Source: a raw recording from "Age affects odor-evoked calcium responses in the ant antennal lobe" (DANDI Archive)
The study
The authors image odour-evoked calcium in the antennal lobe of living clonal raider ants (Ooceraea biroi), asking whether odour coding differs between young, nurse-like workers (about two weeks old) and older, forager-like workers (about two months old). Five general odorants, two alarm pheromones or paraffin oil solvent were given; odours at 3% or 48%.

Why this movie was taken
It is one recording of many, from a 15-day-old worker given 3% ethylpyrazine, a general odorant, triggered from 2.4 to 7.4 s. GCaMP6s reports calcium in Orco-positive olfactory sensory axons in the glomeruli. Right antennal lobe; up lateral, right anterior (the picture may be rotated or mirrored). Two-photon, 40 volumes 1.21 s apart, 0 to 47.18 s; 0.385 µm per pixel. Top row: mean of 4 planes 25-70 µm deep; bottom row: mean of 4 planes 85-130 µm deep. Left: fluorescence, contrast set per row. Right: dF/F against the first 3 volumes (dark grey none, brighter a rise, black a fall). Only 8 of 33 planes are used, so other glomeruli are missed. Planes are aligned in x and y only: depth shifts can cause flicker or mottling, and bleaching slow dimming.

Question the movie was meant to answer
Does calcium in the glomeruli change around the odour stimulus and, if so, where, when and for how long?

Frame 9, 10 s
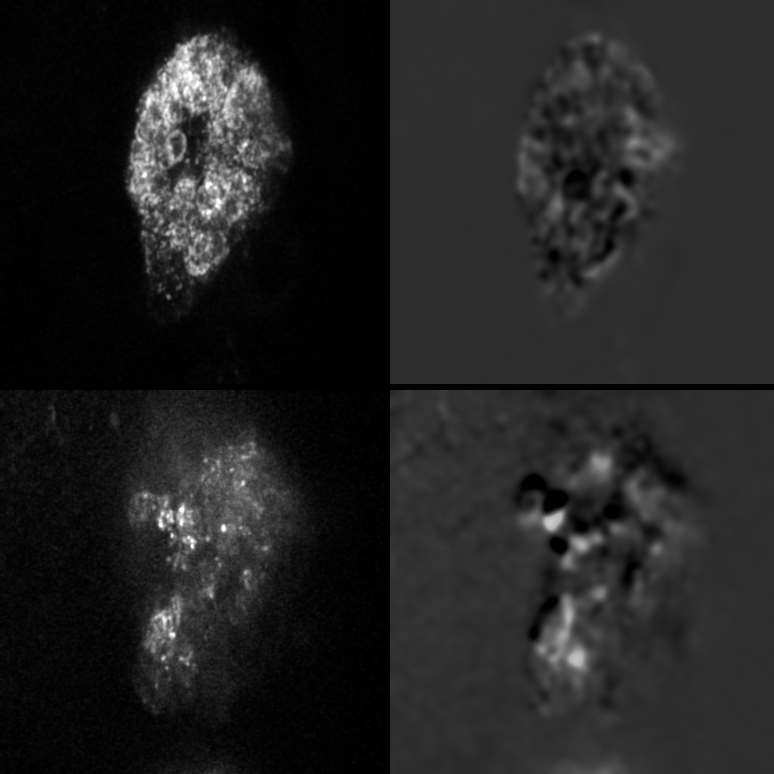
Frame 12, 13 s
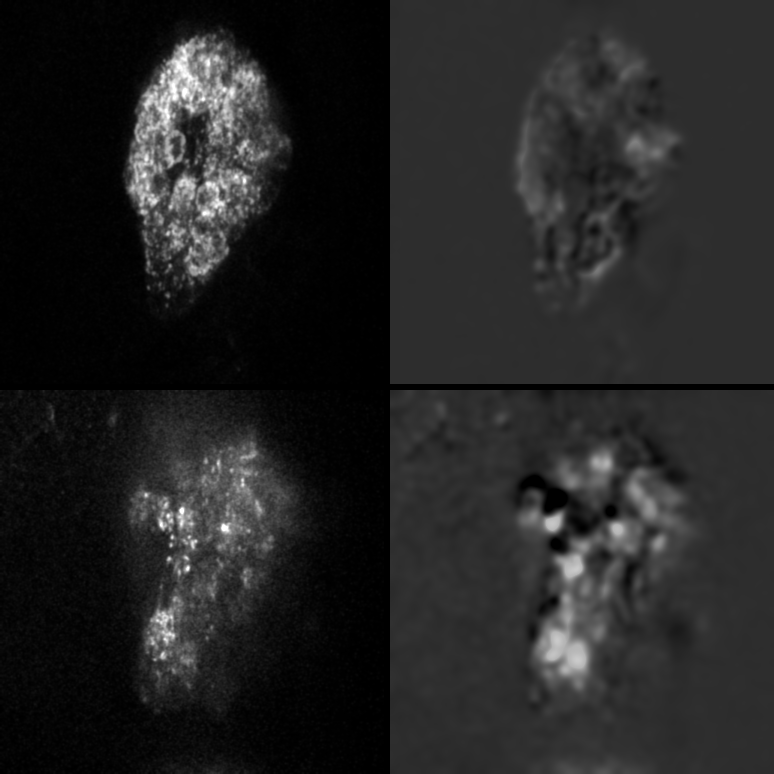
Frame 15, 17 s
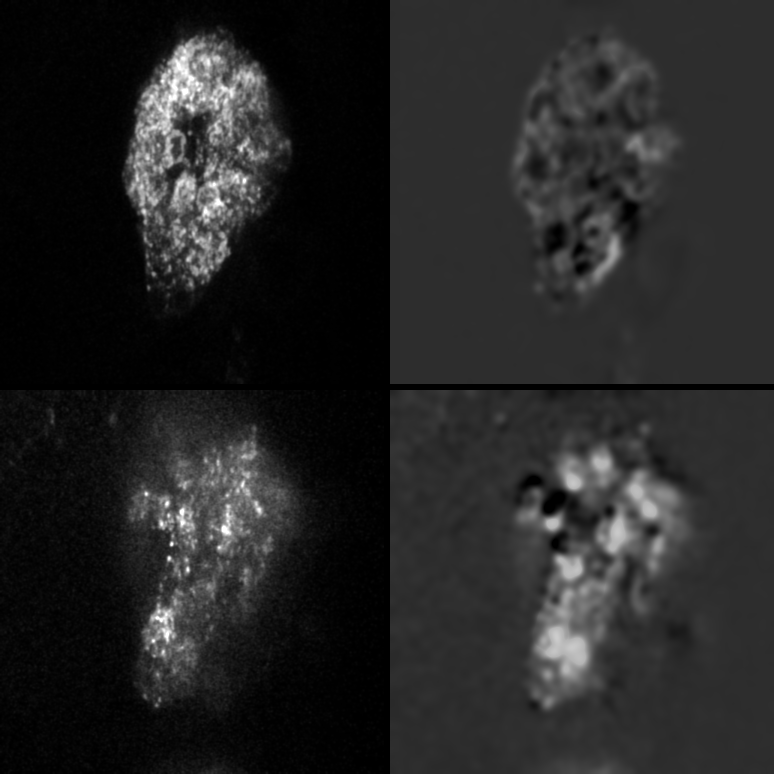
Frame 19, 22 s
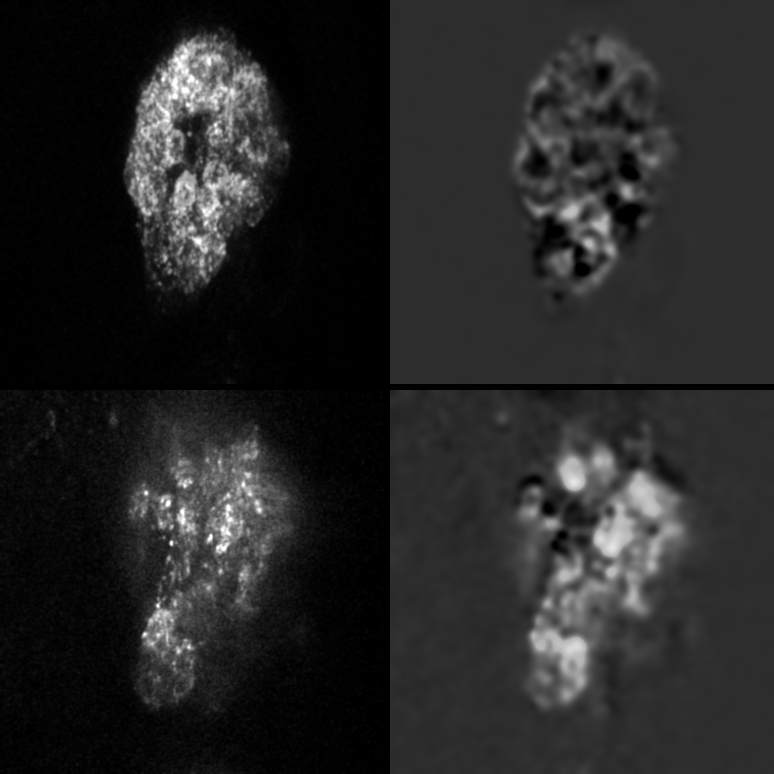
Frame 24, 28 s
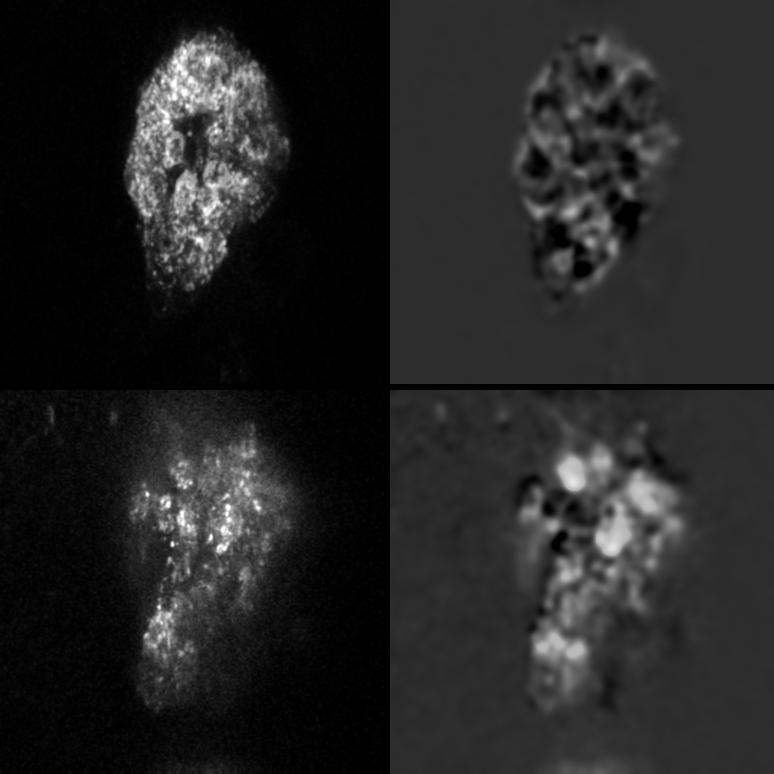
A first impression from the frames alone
Slow calcium rise in one marginal patch keeps growing for about 8 s after the trigger and decays over tens of seconds. The gain starts at 5-6 s and reaches about 40% at 16 s, when the rest of the superficial lobe is nearly back in its baseline arrangement. It has not fully gone by 47 s, by the notes' measurements. GCaMP6s decays over seconds at most in many neurons, so the sensor alone is an unlikely cause. Inference: prolonged receptor firing, odour retained in the sensillum or airstream, or slow presynaptic calcium clearance. A peak well after odour-off suggests accumulation or lingering stimulus rather than simple decay. Motion makes the exact decay uncertain.

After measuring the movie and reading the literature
Ant smell-axon glow outlasts a short odour puff
In 4 of 4 recordings with ethylpyrazine (three young ants), a spot at the front edge of the ant's smell centre brightened and stayed bright after the puff should have ended, with a slow fade in 3 of the 4; why it lasts was not tested, and growth until 16 seconds was seen only in the inner part of one spot.

First, what could not be tested: there is no measured odour pulse, no single planes for 3D tracking and no solvent trial in this ant. The cause of the long response is therefore unknown.

What is seen is a rise at the front edge of the lobe that outlasts the puff. The patch gains 25% over frames 9-16; 0 of 92 equal boxes elsewhere reach this. It is half-risen at 5.3 s and holds its level to about 20 s. Because the brain moves in depth and the display averages planes 15 um apart, I compared only volumes with matching lobe pictures: 5 of 5 late volumes (12-19 s) that match baseline stay at 0.23-0.26, and within the later depth state the patch still falls slowly, 0.14 to 0.08.

Growth to 16 s is not true of the whole patch, which peaks at 10.9 s and is flat in depth-matched pairs. The inner part alone climbs, by 0.07-0.13 in 5 of 5 matched pairs, but 8% of boxes elsewhere grow as much and it follows depth. A slower neighbouring glomerulus is possible.

The response repeats. A spot stays above +15% in at least 9 of 10 volumes from 8.5 to 19.4 s in 4 of 4 ethylpyrazine recordings (three ants), against 5 of 10 in ethanol and 0 of 10 in solvent. The slow fade is seen in 3 of 4 recordings (two ants); rec_16041820, a noisy movie, is near baseline by frames 20-30. Against this reading: in main and its repeat 1-2% of rim disks are as bright, more later; the solvent spot lies in a similar place and climbs relative to the bleaching lobe; ethanol is spoilt by movement.

The authors' own windows, baseline frames 1-5 and peak frames 9-14, with a 3 s delivery delay, make a top at 10-12 s ordinary. The plateau and slow fall exceed usual GCaMP6s decay (established knowledge). Lingering odour or continued firing is my preferred cause (55%, inference); slow clearance and residual motion remain.

Prolonged calcium in smell axons is known in flies (PMC5960692). The source paper plots time courses for alarm-pheromone glomeruli at 48%, and its text does not describe this one. What is left as new is one ant glomerulus and one odour.

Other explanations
1. Depth motion makes the whole patch (10%). For: other rim disks are as bright in main and repeat; averaging 4 planes 15 um apart lets z shift change brightness. Against: 5 of 5 depth-matched late volumes stay at 0.23-0.26; a steady ant (correlation 0.91 or more) repeats it.
2. Depth motion makes the inner part's late growth (50%). For: r = 0.60 with the depth index; 8% of boxes match it. Against: 5 of 5 matched pairs still rise 0.07-0.13; core also rises slowly in the repeat. A slower neighbouring glomerulus is possible, unproven.
3. Lingering or late odour. For: valve delay and vial delivery; deep planes of main and the repeat also climb late. Against: no odour trace; the repeat's outer disk peaks at 7.3 s.
4. Prolonged receptor firing: not separable from 3.
5. Slow calcium clearance or sensor: plateau and fall exceed usual seconds-scale GCaMP6s decay (established knowledge), but axonal buffering is untested.
6. Airflow or solvent response (7%). Against: solvent spot 0 of 10 volumes above +15%, fixed position -0.05. Weak: one movie, another ant, and bleaching there.
7. Bleaching: wrong sign for the rise. Dividing by a dimming lobe lengthens the apparent decay (repeat 26 to 55 s), so raw values are quoted.

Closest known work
Nearest: PMC5960692 (opened). Drosophila sensory-axon calcium in glomeruli shows odour-specific 'prolonged' responses that start with a 10 s odour and outlast it, with pulses checked by photoionisation detector. Same phenomenon and compartment; differs in species, odours and sensor (GCaMP1.3).
PMC11265976 (opened): same dataset; time courses for alarm glomeruli at 48%, one slower decline named; not this patch.
PMC3226658 (not opened, abstract): fly axon calcium depends on odour duration and calcium stores.
PMC13733831 (opened, abstract-length text only): spontaneous events in pupal O. biroi sensory neurons; not odour-locked.
Hart et al. 2023: the id I tried is not in the open collection and search did not return it; unchecked.
Left as new: only that an ant margin glomerulus does this for 3% ethylpyrazine.

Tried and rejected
Whole-patch motion artefact: unlikely after depth matching, same-ant repeat and a steady other ant. Saturation: about 0.05%. Box carried over by whole-lobe registration: missed the active spot in other ants (about 0 in rec_16041820, -0.03 in rec_16035253), so disks were used. Spots chosen on alternate frames, held-out raw gain: 0.48, 0.49, 0.35, 0.31 for ethylpyrazine, 0.15 ethanol, 0.07 solvent; relative to the lobe 0.40, 0.47, 0.48, 0.38, 0.23, 0.19, so the lobe-relative control floor is high. Ethanol is not a clean negative: correlation falls to 0.43 at frame 7. No single decay constant is claimed. Literature searches gave no matching ant time course.

